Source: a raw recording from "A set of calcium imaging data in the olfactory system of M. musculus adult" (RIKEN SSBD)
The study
Two-photon GCaMP imaging in living adult mice, from sensory neurons to mitral/tufted cells, comparing activity during nasal airflow (natural breathing, artificial sniffing or continuous flow) and during odors at several dilutions.

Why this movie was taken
It is one recording of a series with two-odor mixtures under periodic or continuous airflow. Here the odor is 'VALaa', valeraldehyde + amyl acetate, 1:100000 (from the file label; proportions unknown), with periodic airflow, one artificial sniff per 0.6 s (inferred). The tissue is olfactory bulb, mitral/tufted cells, probably their dendrites in glomeruli (inferred). GCaMP variant not recorded. Both panels show the same 509 x 24 µm strip, 0.66 µm per pixel, enlarged 3x. Top: fluorescence in gray, fixed contrast. Bottom: dF/F against the mean of 41-46 s, 4 µm blur: black no change, red +30%, yellow +80%, white +150% or more, blue -25%, cyan -50%. 188 frames, 0.106 s apart, each the mean of 3 scans, cover 41.0 to 60.8 s of a 315 s recording. Odor onset, first of six presentations, is put at about 48 s, inferred rather than recorded. No motion or bleaching correction; detector offset not subtracted. The recording was not chosen for its content and may be uneventful.

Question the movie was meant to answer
Does fluorescence in the strip change with the sniff cycle or around the odor presentation, and if so where, when and in which direction?

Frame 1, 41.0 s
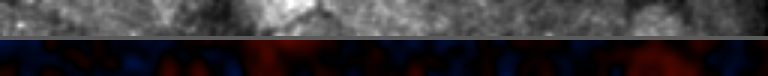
The strip most likely crosses several glomeruli of the olfactory bulb, where mitral and tufted cells spread their dendritic tufts to receive input from sensory axons. In mouse, each glomerulus collects axons from sensory neurons that express one odorant receptor, so neighbouring glomeruli can respond quite differently to the same odor. Sensory axons release glutamate onto the tufts, and depolarization and spikes let calcium in, which brightens GCaMP. Periglomerular and granule cells inhibit the same mitral and tufted cells, so a fall below baseline can be as meaningful as a rise. Sensory neurons also respond to the mechanical push of airflow, so each 0.6 s sniff may drive some glomeruli without odor. The experiment asks how that airflow rhythm combines with a dilute valeraldehyde and amyl acetate mixture.

The tissue is now at pre-odor baseline, about 7 s before the inferred onset. Resting fluorescence is uneven, probably reflecting differences in tuft density and GCaMP expression, with dark gaps that could be vessels or borders between glomeruli. Two regions, the brightest patch and a rounded, glomerulus-like patch toward one end, sit modestly above their own baseline mean, by less than about 30%. This could be a sniff-driven or spontaneous calcium rise, but one frame cannot separate these from slight tissue movement.

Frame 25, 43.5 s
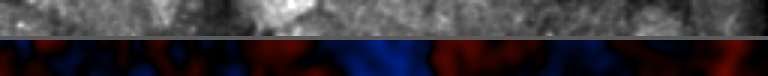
One glomerulus-sized patch of mitral and tufted dendrites, beside the brightest region, rises and falls as a unit about every 0.6 s, before any odor is expected. It peaks near 41.4, 42.0, 42.6 and 43.2 s and is low midway between, averaging about 10 to 20% above and 10 to 15% below baseline. The patch, about 60 µm across, changes up to a steady border while nearby landmarks stay put, which argues against sideways tissue movement.

Probably each airflow pulse excites this glomerulus's sensory axons mechanically, and calcium clears between pulses, perhaps aided by periglomerular inhibition. In other work, airflow alone drove sensory axons in about half of all glomeruli, more strongly in some than others [PMC13116878]. The brightest region fluctuates more weakly, by 5 to 10%, and is high near 42.2, 42.8 and 43.4 s, each about 0.2 s after its neighbour, so it may receive the same airflow later in the sniff.

The end glomerulus, beyond the rounded patch, brightens briefly by about 10% at 43.3 to 43.5 s. With no odor due, this is probably spontaneous activity, and it warns that a single rise there need not mean odor.

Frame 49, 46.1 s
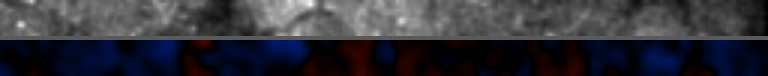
The glomerulus-sized patch keeps swinging as a unit before the inferred odor onset, once per 0.6 s without a missed beat. Its dendrites are high near 43.8, 44.4, 45.0 and 45.6 s, by about 10 to 15% on average, and similarly far below baseline at 44.2, 44.8, 45.4 and 46.0 s. So regular a period suits a machine-timed artificial sniff better than spontaneous activity, which strengthens the airflow reading.

The brightest region swings more weakly in the same cycle but later: it is low when its neighbour is high at 44.4 s and high at 44.1, 44.7 to 44.8 and 45.9 s, about 0.2 to 0.3 s behind. The two glomeruli probably receive airflow-driven input at different latencies, or interglomerular inhibition delays one. The dark, vessel-like line between them holds its place, making sideways movement an unlikely cause.

A smaller patch nearer the rounded one also rises by 5 to 9% at 44.1, 44.7, 45.4 and 46.0 s, around the first glomerulus's lows, so it may follow airflow at a later phase still. No region shows a sustained change.

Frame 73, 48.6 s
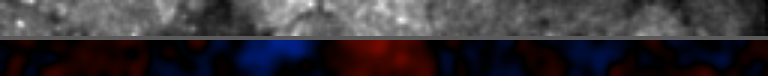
The same glomerulus keeps following its pre-odor rhythm up to and just past the inferred odor onset, with no distinct odor response yet. Its dendrites peak near 46.2, 46.8, 47.4, 48.0 and 48.6 s, by about 8 to 13% on average, and fall 11 to 16% below baseline between peaks. The rise at 48.6 s is no larger than the one at 47.4 s and falls at the same point of the 0.6 s cycle, so airflow-driven input probably explains it. The odor may not yet have reached the receptors, or this dilution may be too weak to add to the airflow drive.

The brightest region dips by about 10% at 47.4, 48.0 and 48.5 s, around its neighbour's highs, and is about 10% high at 47.6 s. It therefore looks like a late follower of the same sniff rather than a true opposite; a longer input latency or sniff-timed inhibition both remain possible. The end glomerulus rises by only 6 to 7% at 46.3 and 46.9 s, and nothing elsewhere persists.

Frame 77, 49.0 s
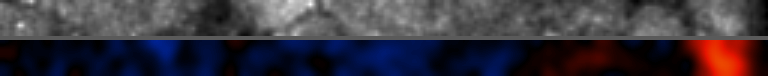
A second glomerulus, just beyond the rounded one at the end of the strip, has switched on abruptly, the first plausible odor response here. Its dendrites are near baseline until 48.8 s, begin to brighten locally by 48.9 s and average about 30% above baseline at 49.0 s, reaching 40% in the brightest part of a zone about 30 µm across. That is nearly three times its brief rise at 43.4 s. The rounded neighbour keeps its shape and stays near baseline, so tissue movement is unlikely. Probably the mixture has reached receptors feeding this glomerulus, whose axons release glutamate and drive calcium entry into the tufts. The timing, about 1 s after the inferred onset, fits, but one rise in a glomerulus that also brightened before odor cannot exclude spontaneous activity.

The airflow-following glomerulus falls from its high at 48.6 s to about 15% below baseline at 48.9 s, half a sniff cycle later, then starts to recover. Weak dips elsewhere precede the strong rise, so inhibition from the newly active glomerulus explains them poorly.

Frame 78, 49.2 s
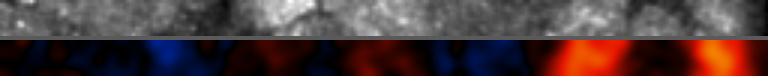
A second glomerulus has now joined the first: the smaller patch on the other side of the rounded one goes from about 5% above baseline at 49.0 s to 35% on average, with 45% in its brightest part, across about 40 µm. The end glomerulus climbs further, to about 40% on average and 55% at its brightest, while the rounded one between them stays near baseline. Spillover or tissue movement could hardly skip it, so the two probably receive separate, receptor-specific input. Two strong responses close together make odor more likely than spontaneous activity.

The second glomerulus lags by about 0.15 s, within one sniff cycle. Its receptor may be less sensitive to this dilute mixture or respond to the other component, or its sensory neurons may be reached later. One sniff cannot tell these apart.

The airflow-following glomerulus is weakly high again, 0.6 s after its 48.6 s high and no larger, so odor adds little there yet. The brightest region is only starting to rise, as it usually does just after its neighbour.

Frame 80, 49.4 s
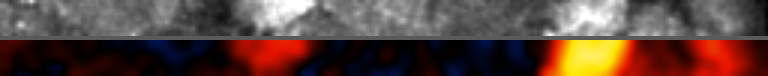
The three responding regions are now at different points of their responses, so the odor signal appears staggered within a sniff. The end glomerulus is already falling, from about 55% to 35% above baseline at its brightest in 0.2 s, while the smaller patch climbs to about 85% on average and just over 100% at its brightest, and its rise slows. The brightest region joins last, going from about 5% to 20% on average, 30% at its brightest. That is well above its pre-odor swings yet 0.2 s after its airflow-following neighbour, its usual place in the sniff, so odor probably strengthens an input that airflow already timed.

In other work, glutamate reaches mitral and tufted dendrites at latencies after inhalation that vary between glomeruli [PMC8059884], which could explain this order. The end glomerulus probably loses its axonal drive between sniffs as calcium clears, perhaps helped by periglomerular inhibition. If so, it should peak again near 49.75 s.

The airflow-following glomerulus returns to baseline, on its usual rhythm. The rounded glomerulus brightens by only about 10%, possibly out-of-focus light from its neighbours.

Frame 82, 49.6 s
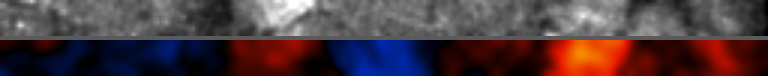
The odor-driven glomeruli are now all losing calcium together, probably the trough between two pulses of sensory drive. The smaller patch peaks at just over 100% above baseline in its brightest part at 49.4 s, then falls to roughly 75% and 55% over the next 0.2 s. The brightest region slips from about 30% to 20%, and the end glomerulus from about 35% to 25%. Sensory axons are probably releasing less glutamate while calcium is cleared, perhaps helped by periglomerular inhibition, and the indicator's own decay slows the visible fall. None has reached baseline, so the next pulse may add to leftover calcium.

The airflow-following glomerulus sinks to about 12% below baseline, no deeper than at 48.9 s, so its usual sniff trough explains this without odor-evoked inhibition. Weak dips return in tissue beyond the brightest region, as they did before the first odor rise.

The end glomerulus keeps falling, as expected this early: one sniff after its first peak comes only near 49.75 s.

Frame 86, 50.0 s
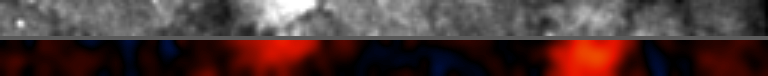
A second pulse of drive now re-excites the glomeruli unequally. The airflow-following glomerulus recovers from about 12% below baseline to 7% above at 49.8 to 49.9 s, 0.6 s after its last high, and is at baseline again by 50.0 s. The brightest region bottoms out near 7% at 49.7 s and climbs to about 20% at 50.0 s, equal to its first odor-period high 0.6 s earlier and again about 0.2 s behind its neighbour.

The smaller patch decays more slowly, from about 40% to 25% on average by 49.9 s, then regains about 5% at 50.0 s, a possible weak second response riding on leftover calcium. The end glomerulus shows no second rise and falls to about 7%. It probably skipped this pulse: receptor adaptation, feedback inhibition of its axon terminals or uneven odor delivery could each explain that, and the brightest region's return argues against a uniform loss of odor.

The pulse need not be the sniff itself. In companion recordings of this strip under continuous airflow, the end glomerulus and smaller patch also respond twice, about 0.6 s apart, so pulsed odor delivery could set the spacing.

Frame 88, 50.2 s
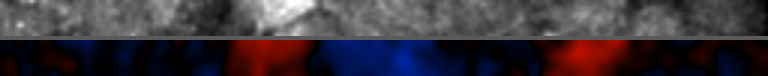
The glomeruli have entered another trough between pulses, and the end glomerulus has lost its response altogether. The airflow-following glomerulus drops from baseline to about 10% below it by 50.2 s, roughly 0.6 s after its last low and no deeper. Its sniff rhythm therefore continues, and there is still no sign of added odor-evoked excitation or inhibition there.

The smaller patch falls from about 40% to 20% above baseline at its brightest in 0.2 s, faster than its decay before 50.0 s. That makes its small rise at 50.0 s more likely a real second response, weaker than the first. The brightest region declines from nearly 20% to 12% on average, so both keep leftover calcium as axonal drive probably wanes.

The end glomerulus is now at baseline, supporting a skipped pulse, probably through adaptation or presynaptic inhibition, though weaker odor delivery remains possible. If odor is still present, the next pulse should lift the brightest region and the smaller patch again near 50.6 s.

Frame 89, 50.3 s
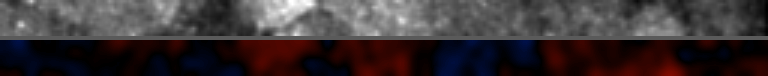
The sniff cycle is turning while the odor-driven calcium keeps draining. The airflow-following glomerulus swings from about 10% below baseline to about 6% above it within 0.1 s. That suits its next high, due near 50.4 s, and shows no added odor drive. Weak dips remain in the tissue beyond it, as they did before odor, so odor-evoked inhibition need not be invoked.

The smaller patch loses most of its remaining signal, from about 16% above baseline to 4% on average, and the brightest region eases from about 12% to 7%. Both are probably between bouts of axonal glutamate release, leaving little calcium for the next response to build on. The patch's drop is quick for indicator decay, so noise may exaggerate it.

The rounded glomerulus brightens broadly by about 6%, up to 15% at its brightest, while the end glomerulus stays at baseline. With the smaller patch now so dim, stray light from it is a poor explanation, and no sideways shift accompanies the rise. Weak late input is plausible, as is a small change in focal depth.

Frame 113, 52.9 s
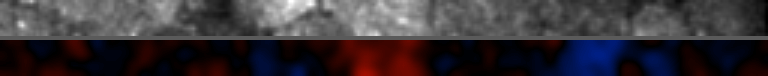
The odor response fades while the airflow-following glomerulus keeps its rhythm. The brightest region rises a third time, to about 12% at 50.5 s, close to when the next pulse was due but weaker, then returns to baseline by 51.5 s. The rounded glomerulus peaks at about 9% at 50.4 s, a weak and late response at most.

The smaller patch misses a third response and sinks below its pre-odor level by 50.7 s, averaging about 5% low. It dips to around 10% low at 51.0, 51.7 and 52.9 s, near its neighbour's highs, and almost recovers at 51.9 and 52.4 s. A sniff-timed dip suggests a neural cause rather than steady focus drift: sensory axons may release less glutamate, interneurons may inhibit the dendrites, or firing may undershoot after strong drive.

The end glomerulus brightens once more, to about 16% on average and 26% along an oblique band at 51.2 s, and is near baseline by 51.6 s. It rises about 0.2 s after the airflow-follower's high, as its pre-odor rise at 43.4 s did, whereas its odor response came before that high. Spontaneous activity therefore explains it at least as well as leftover odor.

The airflow-following glomerulus peaks every 0.6 s, by about 8 to 14%.

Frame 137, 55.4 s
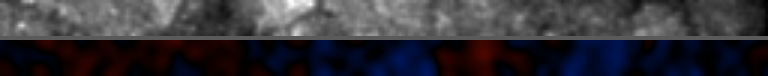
The odor-driven glomeruli have gone quiet while airflow drive continues. The end glomerulus and the brightest region show no further clear rise, so the odor has probably ended or their response has adapted; without the valve timing I cannot say which. The airflow-following glomerulus peaks at 53.4, 54.0, 54.6 and 55.2 s, once per 0.6 s, with lows of about 8 to 12% below baseline between. The 53.4 s peak reaches 17% on average and the others 8 to 10%, so individual sniffs probably drive it unequally.

The smaller patch stays about 5% below its pre-odor level on average, and 11% below at 54.7 s, still some 5 s after its strong response. That is long for a simple calcium undershoot and favours reduced tonic firing. In other work, suppressed calcium in mitral and tufted cells usually came with reduced glutamate input rather than with inhibition alone [PMC8059884]. General bleaching explains it poorly, since the drop began within a second of the response. A similar dip follows the response in companion recordings of this strip, which makes chance focus drift less likely.

Dendrites between this patch and the airflow-follower brighten by only 2 to 3% at 53.7 and 55.4 s, when the airflow-follower is low, perhaps another late sniff phase.

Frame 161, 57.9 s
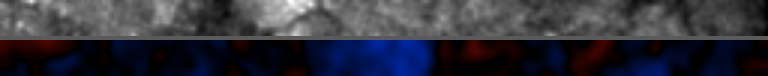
The airflow-following glomerulus keeps its rhythm about 10 s after the inferred odor onset, and nothing resembling the earlier odor response returns. Its dendrites are high near 55.7, 56.4, 57.0 and 57.6 s, by about 7 to 13% on average, and 10 to 13% low between. Period and swing are close to those before odor, so the odor left no clear lasting gain or loss in its probable airflow drive. The brightest region is about 8% low at 56.9 and 57.4 to 57.5 s and averages 3 to 4% below its early level.

The smaller patch is still about 10% low at 55.9 s but then recovers, staying around baseline from about 56.5 s. It is weakly high, by about 5%, at 56.7 and 57.4 s, when the airflow-follower is low. Reversible suppression, through reduced glutamate drive, local inhibition or reduced tonic firing, therefore looks likelier than bleaching or steady focus drift.

The vessel-like border keeps its place and outline through the airflow-follower's highs and lows, so sideways movement does not produce the swings. A small change in focal depth cannot be ruled out this way.

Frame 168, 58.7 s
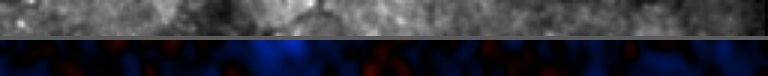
The airflow-following glomerulus completes one full sniff cycle on its established period. Its dendrites go from about 11% below baseline at 57.9 s to 11% above at 58.2 s, are about 11% low again by 58.5 to 58.6 s and return to baseline at 58.7 s. Airflow-driven glutamate release followed by calcium clearance probably explains the swing, with no sign of renewed odor drive.

The brightest region stays mostly 5 to 8% below baseline from 58.0 s onward, easing to 2% at 58.3 s, about 0.2 s after its neighbour's high. Its own small sniff response thus seems to ride on a lowered level. Weak inhibition or reduced tonic firing could explain the lowering; slow bleaching or focus drift could too, since the rounded and end glomeruli are also a few percent low.

The smaller patch holds its recovery. It is about 3% up at 58.0 and 58.6 s, around the airflow-follower's lows, and 5% down near 58.3 s, which fits its own later sniff phase, though swings this small are close to noise.

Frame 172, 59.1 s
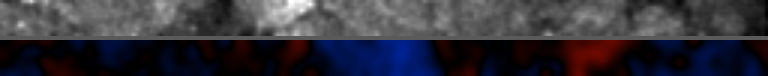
The sniff cycle passes through three glomeruli in sequence. The airflow-following glomerulus leads: it is about 5 to 7% above baseline at 58.8 and 58.9 s, 0.6 s after its last high, and falls to about 10% below by 59.1 s. The brightest region is still about 6% below baseline at 58.8 s but 2 to 3% above by 58.9 to 59.1 s. Last, the smaller patch rises to about 4% at 59.0 s and 8% at 59.1 s, with 13% in its brightest part, while its rounded neighbour stays near baseline.

Each step is small, but the order repeats: over the pre-odor and late cycles together, the brightest region follows the airflow-follower by about 0.2 s and the smaller patch by about 0.3 s, half a cycle. Input latency or sniff-timed inhibition probably sets this order. At a tenth of the patch's odor peak, its rise is better explained by airflow than by residual odor, though noise or a depth shift could add to it.

The brightest region's return to baseline shows that its lowered level still carries the sniff response.

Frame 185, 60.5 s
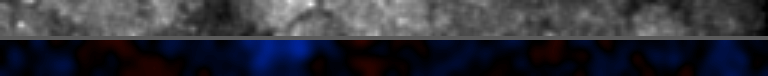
The airflow-following glomerulus ends the interval still cycling, with no new odor response around it. Its dendrites swing from about 10% below baseline at 59.1 s to 9 to 12% above at 59.3 to 59.4 s, then fall to 11% below at 59.7 s. They reach only 5% above at 60.0 s and are 12% low again at 60.3 s, so every 0.6 s sniff is followed but not equally, probably because each pulse drives its axons to a different degree.

The smaller patch loses its rise by 59.3 s, as expected for a response that belongs to one part of the sniff, and is weakly up again, by about 4%, at 60.2 and 60.4 s, around the airflow-follower's next deep low. Its late sniff phase therefore continues, weakly.

The brightest region is mostly 4 to 8% low from 59.3 s. Lasting suppression, slow bleaching or focus drift could each explain that; its dip is often strongest beside the dark gap, keeping a depth shift plausible.

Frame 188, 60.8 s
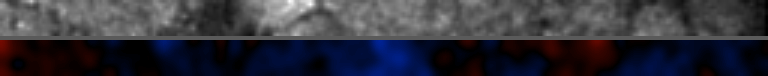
The airflow-following glomerulus runs through one more sniff cycle as the movie ends, about 13 s after the inferred odor onset. Its dendrites rise together to about 6% above baseline at 60.6 s, return to baseline at 60.7 s and are about 8% below by 60.8 s. That follows its low at 60.3 s by roughly one sniff, so its probable airflow drive continues without renewed odor excitation.

The smaller patch brightens by about 3%, up to 12% at its brightest, just as its airflow-following neighbour nears its low. It was also weakly up at the neighbour's lows near 59.1 and 60.3 s, so later airflow input remains the best reading, though noise could produce any single rise this small.

The brightest region remains weakly low, and the end glomerulus is quiet. Odor thus evoked brief, staggered rises in three glomeruli, while the airflow rhythm outlasted them, strongly in a fourth and weakly in two of those three.

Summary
Mitral and tufted cells spread dendrites in glomeruli, where sensory axons release glutamate and the resulting calcium entry brightens GCaMP; local interneurons can lower it. Throughout the movie, one glomerulus rose and fell once per 0.6 s by roughly 10 to 15% either side of baseline, probably because each airflow pulse excited its sensory axons mechanically. The brightest region and a smaller patch followed the same cycle more weakly, about 0.2 and 0.3 s later. About 1 s after the inferred odor onset, the end glomerulus switched on (49.0 s, averaging 40% at 49.2 s). The smaller patch followed (85% at 49.4 s), then the brightest region (20%). The rounded glomerulus between the first two rose by only about 10%, suggesting receptor-specific input. The brightest region responded again at 50.0 s and weakly at 50.5 s, the smaller patch perhaps weakly at 50.0 s. The end glomerulus brightened again only at 51.2 s, perhaps spontaneously, since it had also risen before odor at 43.4 s. The smaller patch then sat about 5% below baseline until about 56 s before recovering.

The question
Yes for both, with limits. Fluorescence follows a 0.60 s period, in both directions, strongly in one glomerulus and through every one of its 33 cycles; the brightest region and smaller patch show it weakly and later in the sniff. In two companion recordings of this strip under continuous airflow the rhythm is absent, and in the other periodic recording it is equally strong, so artificial sniffing is its likely source. Around the inferred odor onset, three regions rise between 49.0 and 50.2 s, and one later falls below baseline for several seconds. The same three rise in all three companion recordings, in a similar order, which supports odor over spontaneous activity. The airflow-follower shows no clear odor effect. Airflow and valve times were not recorded, so absolute sniff phase and odor timing stay unknown. Sideways movement is about 0.1 µm and does not explain the swings; small depth shifts may add to the weakest ones. The detector offset was not subtracted, so real fractional changes may be larger.

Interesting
1. Airflow and odor reach overlapping but differently weighted glomeruli. The airflow-follower ignores this mixture, the end glomerulus responds mainly to odor, and the brightest region follows both, with its odor rises at its usual place in the sniff. Mechanosensitive axons could explain this: in other work airflow alone drove axons of about half of glomeruli [PMC13116878]. I am confident of the pattern, but the mechanism is a guess. Test by imaging the sensory axons and blocking one nostril, with a calcium-insensitive reference dye.

2. The responding glomeruli start in sequence, near 49.0, 49.15 and 49.25 s, and the end one apparently skips the second pulse. Receptor sensitivity, presynaptic inhibition or different mixture components could explain this. Under continuous airflow it does respond twice, about 0.6 s apart, so pulsed odor delivery rather than sniffing may set that spacing. I am fairly confident of the order, but not of the cause. Test with all six presentations, each odor alone and recorded valve and airflow times.

3. The smaller patch stays about 5% low on average, dipping to about 10%, from 50.7 to 56 s, then recovers. A similar dip follows its response in the companion recordings, so focus drift is an unlikely cause. It could be reduced glutamate drive, which usually accompanies suppressed calcium in these cells [PMC8059884], or lasting inhibition. Confidence is moderate for the dip and low for the cause. Test with a glutamate sensor on the same dendrites and by locally blocking GABA receptors.

